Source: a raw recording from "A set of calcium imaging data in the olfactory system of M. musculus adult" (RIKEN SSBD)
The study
The collection holds in vivo two-photon GCaMP recordings from the adult mouse olfactory system (sensory neuron cell bodies, their axon terminals in glomeruli, and mitral/tufted cells), comparing activity during nasal airflow and during odors at several dilutions.

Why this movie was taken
It is one recording of many and was not chosen for what it shows. A living, tracheotomized mouse receives ethyl hexanoate 1:100 (inferred from the file label) for 12 s under artificial sniffing, one cycle per 0.6 s (inferred). GCaMP3 reports calcium in mitral/tufted cells, inferred to be dendrites in glomeruli. Stimulus times are not recorded; onset near 55 s is inferred from signal timing in sampled trials of this series, so it is not independent evidence of response timing. Both panels show the same 449 x 24 µm strip, 0.66 µm per pixel. Top: fluorescence, lightly smoothed. Bottom: dF/F against the mean of 48-53 s, 4 µm blur: black no change, red +30%, yellow +80%, white +150% or more, blue -25%, cyan -50%. There are 273 frames, 0.102 s apart, each the mean of 3 scans, covering 48.0-75.8 s of an 81 s recording. Detector offset was not subtracted; motion and bleaching were not corrected.

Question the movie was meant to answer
Does mitral/tufted calcium fluorescence change around the odor period, where in the strip, and with what time course, including any relation to the sniff cycle?

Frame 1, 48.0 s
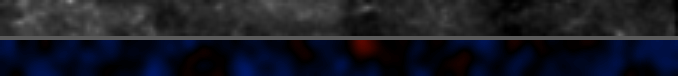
Mitral and tufted cells, the output neurons of the olfactory bulb, each send a primary dendrite into a glomerulus, where its tuft receives glutamate from sensory axons that, as known from other work, generally share one odorant receptor type. Local interneurons shape that input through inhibition, and depolarized tufts admit calcium through voltage-gated channels and NMDA receptors, which GCaMP3 reports with a lag of some tenths of a second. Because many sensory neurons also respond to air pressure, each artificial sniff may drive the tufts even without odor. Ethyl hexanoate, a fruity ester, will test which stretches of this strip are excited or suppressed, and whether they follow the 0.6 s cycle.

For now the tufts appear to be at rest. Resting GCaMP3 fluorescence forms finely mottled neuropil, probably the dendrites of several glomeruli, with dimmer gaps that may be periglomerular borders or vessels. Most of the strip sits a few percent below its baseline mean, as expected from noise or a low point in ongoing activity. One small patch beside the central dim gap is about 10% above its mean; a spontaneous dendritic event is possible, but in such dim tissue noise or slight movement explains so small a rise just as well. One frame cannot reveal sniff coupling.

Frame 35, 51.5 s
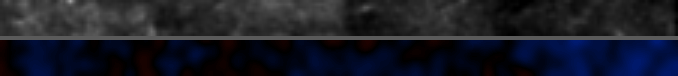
Even without odor, the tufts rise and fall with the artificial sniff. GCaMP3 crests once every 0.6 s along the whole strip, with a peak-to-trough swing of about 7-11%, and every region crests at nearly the same moment. Sensory neurons sensitive to the pressure of each airflow pulse probably send the tufts a small, synchronous volley; in other work, sensory terminals and mitral and tufted cells of anesthetized mice follow the sniff rhythm (PMC7378796). Breathing movement is less likely, because the tissue shows no clear shift at this rhythm, although a slight change of focus with the nasal suction would be harder to exclude.

The crests vary in size from sniff to sniff. The one near 50.7 s reaches about 10-13% above the mean in the rightmost stretch but only about 1% in the middle, and the next crest on the right is almost absent. The trough that follows is deep there, so by 51.5 s the right lies roughly 10% below its mean. The regions therefore share a rhythm but not the exact strength of each beat, perhaps because their glomeruli differ in sensory input or in local inhibition.

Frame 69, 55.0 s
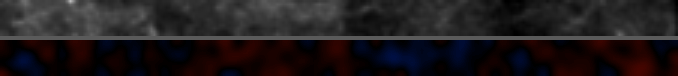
The tufts keep following the airflow rhythm, and no odor response has begun. GCaMP3 still swings by about 7-12% every 0.6 s, in step along the strip. The rightmost stretch climbs out of its 51.5 s low within half a cycle, as the next crest arrives. The rise in the bright neuropil left of the central boundary at 54.3 s is another crest, averaging about 7% with patches near 12%, and it fades within a few tenths of a second. The oblique process on the right brightens by up to about 15% at 53.1 s, again on a crest, so airflow-driven dendritic calcium is a better explanation than movement.

Under this rhythm the two sides of the central boundary differ slightly. Averaged over a sniff, the near side stays close to its mean while the far side sinks about 2-3% below it. They may be different glomeruli with partly separate ongoing input, although so small an offset proves little.

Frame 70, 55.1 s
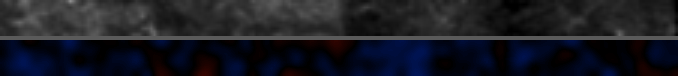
The tufts show no odor-evoked calcium rise at the inferred onset; they are on the falling side of an airflow-driven beat. Within a single 0.1 s step, GCaMP3 slips by about 3-5 percentage points, leaving most of the strip 1-6% below its mean. The step comes just after a sniff crest, and it matches in size and place the steps at the same point of the two preceding sniffs. Only small patches, mostly in the neuropil left of the central boundary, stay slightly above their mean.

Odor-driven inhibition is therefore not needed to explain the fall, and suppression would probably differ between glomeruli, whereas this decline is shared. As the sensory volley of each sniff ends, the tufts presumably fire less and their calcium is cleared. A tissue shift of a few tenths of a micrometer near this moment could add a little, but it would not by itself produce a change that recurs with every sniff.

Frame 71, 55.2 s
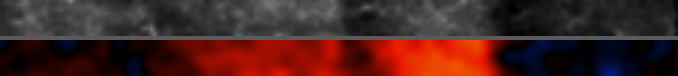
The tufts in the middle of the strip have abruptly filled with calcium, probably because a synchronous volley of sensory input has made mitral and tufted cells fire a burst. Within one 0.1 s step, GCaMP3 in the stretch just beyond the central gap climbs from slightly below its mean to about 40-50% above, and the neuropil on the near side of that gap reaches roughly 20-25%. The gap itself rises less, and the rightmost stretch stays at or below its mean beyond a sharp edge along a dim border. This supports separate glomeruli with different input strengths. Because the mottled texture brightens in place, movement is a poor explanation.

The rise exceeds the earlier baseline fluctuations, so odor drive is likely, though the inferred onset came from signals like this and airflow input may contribute. My stated reporter lag of some tenths of a second was probably too long for the start of a strong response.

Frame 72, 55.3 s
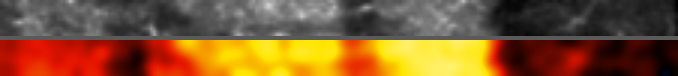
The tufts are still loading with calcium, and the burst now takes in a third region. GCaMP3 beyond the central gap doubles its rise to roughly 90-100%, while the neuropil on the near side jumps from 20-25% to about 65-80%. The near side is catching up, so its smaller signal at 55.2 s partly reflected a later start, not only weaker input as I suggested.

The left end, near its mean one step ago, reaches about 30%, with a barely changed dim band separating it from the middle. It is probably another glomerulus with a slightly later or weaker drive; a weak response would also take longer to emerge from noise.

The rightmost stretch remains sharply cut off. It rises to only about 5-15%, within its earlier fluctuations, apart from a patch near 30% along the oblique process, which could be dendritic calcium or slight movement. The intermediate rise in the central gap may include scattered light from neighbouring tufts.

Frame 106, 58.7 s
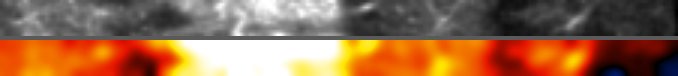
The glomerular tufts are now driven strongly by each sniff. After the first surge the left end pauses near 50% above baseline at 55.7 s, then jumps to about 85% on the next cycle at 56.0 s, as if each inhalation brings fresh odor to the sensory neurons. From then on its GCaMP3 signal swings by 25-35 percentage points every 0.6 s, three to four times the airflow-only swing. The inner right tufts and the oblique process swing together with it by about 20 points.

Under this rhythm the glomeruli diverge, though the odor is presumably still present. Both sides of the central gap pass the 150% display ceiling by 55.9 s. The tufts beyond the gap then fall to about 85-90% by 57.8 s and 50% by 58.7 s, with a thin process staying brighter. The near side remains at or near the ceiling; its unclipped fluorescence peaks near 56.5 s and has fallen only about 15%.

Bleaching would not pick out one glomerulus, so drive there has probably weakened through sensory adaptation or local inhibition. In other work, glutamate input itself adapts differently between glomeruli (PMC8059884).

I was wrong to treat the rightmost stretch as one unit. Its inner part holds about 45-50%, while its outer part rises to 20% and sags to about 13%; its brief dips toward baseline are sniff troughs, so they need no inhibition.

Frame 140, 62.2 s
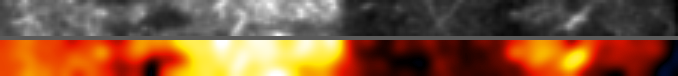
The glomeruli now beat to the sniff in two groups with different timing. In each 0.6 s cycle the near-side tufts, once below the display ceiling, crest about 0.2 s before the left end and the inner right tufts. The tufts beyond the gap share the near side's timing, and this order matches the burst itself, which began in these two regions about 0.1 s before it reached the others. Before odor all regions crested together, so the odor has changed when each glomerulus is driven within a sniff, probably through receptor affinity and local inhibition.

The tufts beyond the gap lose most of their extra calcium, from about 50% above baseline to 10%, over a time that outlasts the indicator's usual decay, so firing probably tapers. The near side declines only from about 140% to 115-120%, while its swing grows to about 20 points. The left end stays near 50-55% on average, swinging by about 22 points, and the outer right beats more strongly each cycle.

A rounded patch beside the dim oval, about 10 µm across, behaves differently. It rises from about 59.5 s, peaks near 65% at 61.2 s and falls to about 50% by 62.2 s, with little sniff rhythm. Its size fits a juxtaglomerular cell body.

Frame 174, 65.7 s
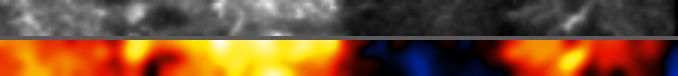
The tufts beyond the central gap have now returned to their starting level while the odor is presumably still present. Averaged over a sniff, GCaMP3 there drifts from about 10% above baseline to about 1%. The lower patch at 65.7 s, averaging about 3% below baseline, is the trough of a swing of about 8 points that still accompanies each sniff, so these tufts are not clearly suppressed. Their odor drive has faded but their rhythm has not, as expected if adaptation removed the odor signal and left airflow input.

Across the gap, the near-side tufts decline more slowly, from about 117% to 96%, and their sniff swing grows to about 25 points. The left end falls from about 54% to 42% and its swing shrinks from about 22 to 15 points, so different glomeruli change their sniff response in opposite directions. Near side and left end keep their offset in timing.

The patch beside the dim oval falls to about 35% at 62.9 s, then climbs to about 75% by 65.7 s, completing one slow wave of some 4.5 s. It brightens and dims in place, whereas the tissue drifts slowly, by about 1-2 µm since the odor began, and does not move back and forth with it. A slowly fluctuating cell is therefore likelier than movement.

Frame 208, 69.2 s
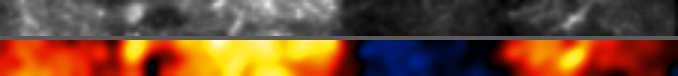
The strong sniff-by-sniff drive collapses at about 67 s, probably because the odor has ended. Within one or two cycles the near-side swing drops from about 26 percentage points to 5, and the left end and inner right swings halve to about 7-8. This comes close to 12 s after the rise at 55.2 s, so it supports the inferred odor period from within the movie. A weak rhythm remains, as expected if only airflow still drives the tufts.

The near-side tufts do not simply shut off. Their calcium climbs from a sniff average of about 86% to 104% at 67.5-68 s, and the deep troughs between sniffs vanish, before it eases to about 86% by 69.2 s. This looks like an odor-offset response, perhaps release from inhibition timed to each sniff; in other work some juxtaglomerular neurons fire at odor offset (PMC3578271). Continued firing on lingering odor or recurrent excitation could hold the signal above baseline.

Beyond the gap, the tufts rise briefly to about 10% at 67.2 s, then sink to an average of about 6% below baseline by 69.1 s. Inhibition is possible, but the tissue has drifted nearly 2 µm since rest, which could produce so shallow a deficit. The patch beside the dim oval drops to about 38% at 67.6 s and recovers to 70%, another slow wave.

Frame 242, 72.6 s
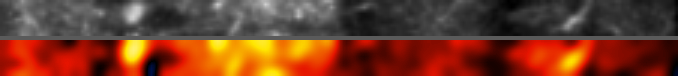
The tufts beyond the central gap regain their responsiveness to the sniff, as the glomeruli that stayed active run down. Their sniff-averaged GCaMP3 rises from about 6% below baseline to near zero by 71.5 s and about 10% above it by 72.6 s, farthest from the gap first. At the same time their sniff swing grows from about 6-8 to 16 percentage points, so the high values of 15-24% near 72.5 s are the crest of a strengthening beat. Airflow-driven input is probably returning as sensory neurons recover from adaptation or local inhibition lifts, some five seconds after the drive collapsed.

The near-side tufts ease from about 86% to 51%, too slowly for the indicator alone, so firing probably lingers. The left end holds about 30-34% on average, with a swing near 10 points, and the inner right declines only slightly. The left end again crests at its pre-odor moment, while the tufts on both sides of the gap still crest out of step with it. These opposite trends make bleaching an unlikely cause of the earlier deficit, though slow drift remains possible.

The patch beside the dim oval climbs from about 70% to 80-85% and stays there, its slow waves paused. It does not follow its neighbours, so it is probably a separate cell.

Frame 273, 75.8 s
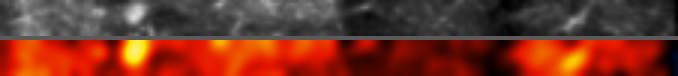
The tufts beyond the gap now respond to each sniff more strongly than they did before the odor. Their average GCaMP3 signal rises from about 10% to 20% above baseline by 74.2 s and then stays there. On each sniff it swings between roughly 10% and 30%, about twice the pre-odor swing of 8 points. They also keep the different timing they acquired during the odor, about 0.3 s from the original crest, so they have not returned to their earlier resting state. Lifted inhibition or altered sensory excitability could raise their response to airflow, or a trace of lingering odor could add to it.

The near-side tufts run down further, from about 50% to 40% on average, nearly nine seconds after the sniff drive collapsed. Because this outlasts the indicator's decay, firing probably persists on lingering odor or recurrent excitation within the glomerulus. I was wrong to group the left end and inner rightmost tufts with this decline: averaged over a sniff they hold nearly steady, about 30-34% and 36%, as does the outer right at 16-20%.

The patch beside the dim oval stays near 85-90% while the near side falls. Its steady, high calcium keeps it distinct from the tufts around it, as expected of a separate juxtaglomerular cell.

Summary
Mitral and tufted cells receive sensory input through dendritic tufts in glomeruli, where local interneurons can restrain them. GCaMP3 reports the calcium that enters when these tufts are excited. From 48 to 55.1 s, calcium along the whole strip rose and fell in step by about 7-11% with each 0.6 s sniff, probably through airflow-driven sensory input. At 55.2 s it rose abruptly on both sides of the central gap, reaching the left end by 55.3 s, and by 55.9 s exceeded 150% above baseline beside the gap.

During the inferred odor period most responding tufts swung by 15-35 percentage points with each sniff, in two groups with different timing. Tufts beyond the gap lost nearly all their extra calcium by about 65 s, although a small sniff rhythm remained. Near-side tufts declined slowly. At about 67 s the strong sniff drive collapsed and the near side rose briefly. Beyond the gap, calcium dipped to about 6% below baseline near 69 s, then recovered from 72 s to about 20% above it, with a larger sniff swing than before odor.

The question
The movie answers this largely. Fluorescence rises within 0.1-0.2 s at 55.2-55.3 s, first and most strongly around the central gap, later and more weakly at the left end and right. It is transient beyond the gap and sustained on the near side, left end and inner right.

Sniff coupling is clear. Before odor, the 0.6 s rhythm explains most of the fluctuation, and all regions crest together. During odor, the tufts on both sides of the gap crest about 0.2 s before the left end and inner right, with the change in timing falling at the glomerular borders. Notes based on views one sniff apart could not show this. Three further ethyl hexanoate trials in the same tissue repeat the spatial pattern, the two-group timing and the collapse near 67 s, supporting odor as the cause. Valve times and an air-only trial are missing, so absolute latency is not established, and slow tissue drift of up to about 2 µm may affect late, shallow changes.

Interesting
First, odor splits one common airflow rhythm into two timings, one for each group of glomeruli. Receptor affinity or local inhibition could set the phase. I am confident of the split, not of its mechanism. Imaging sensory terminals alongside the tufts, at several dilutions and with GABA receptors blocked, would separate input from inhibition.

Second, the response changes at the likely odor end. Near-side tufts rise as their sniff swing vanishes, and some five seconds later tufts beyond the gap regain a sniff swing about twice their earlier one. Release from inhibition or recovery from adaptation could explain both. Both changes recur in the other trials, whereas the dip below baseline does not clearly recur, so I do not count it as suppression. Varying odor duration would show whether these changes follow the offset.

Third, a patch about 10 µm across beside the dim oval fluctuates in slow waves of about 4.5 s, peaking at 61.2 and 65.7 s, before holding near 85%. Similar slow waves, with different later timing, appear at this place in the other trials, so a cellular response, perhaps of a juxtaglomerular cell, is likely and displaced tissue is not. Its identity is unknown; volumetric imaging with a cell-type marker would reveal it.

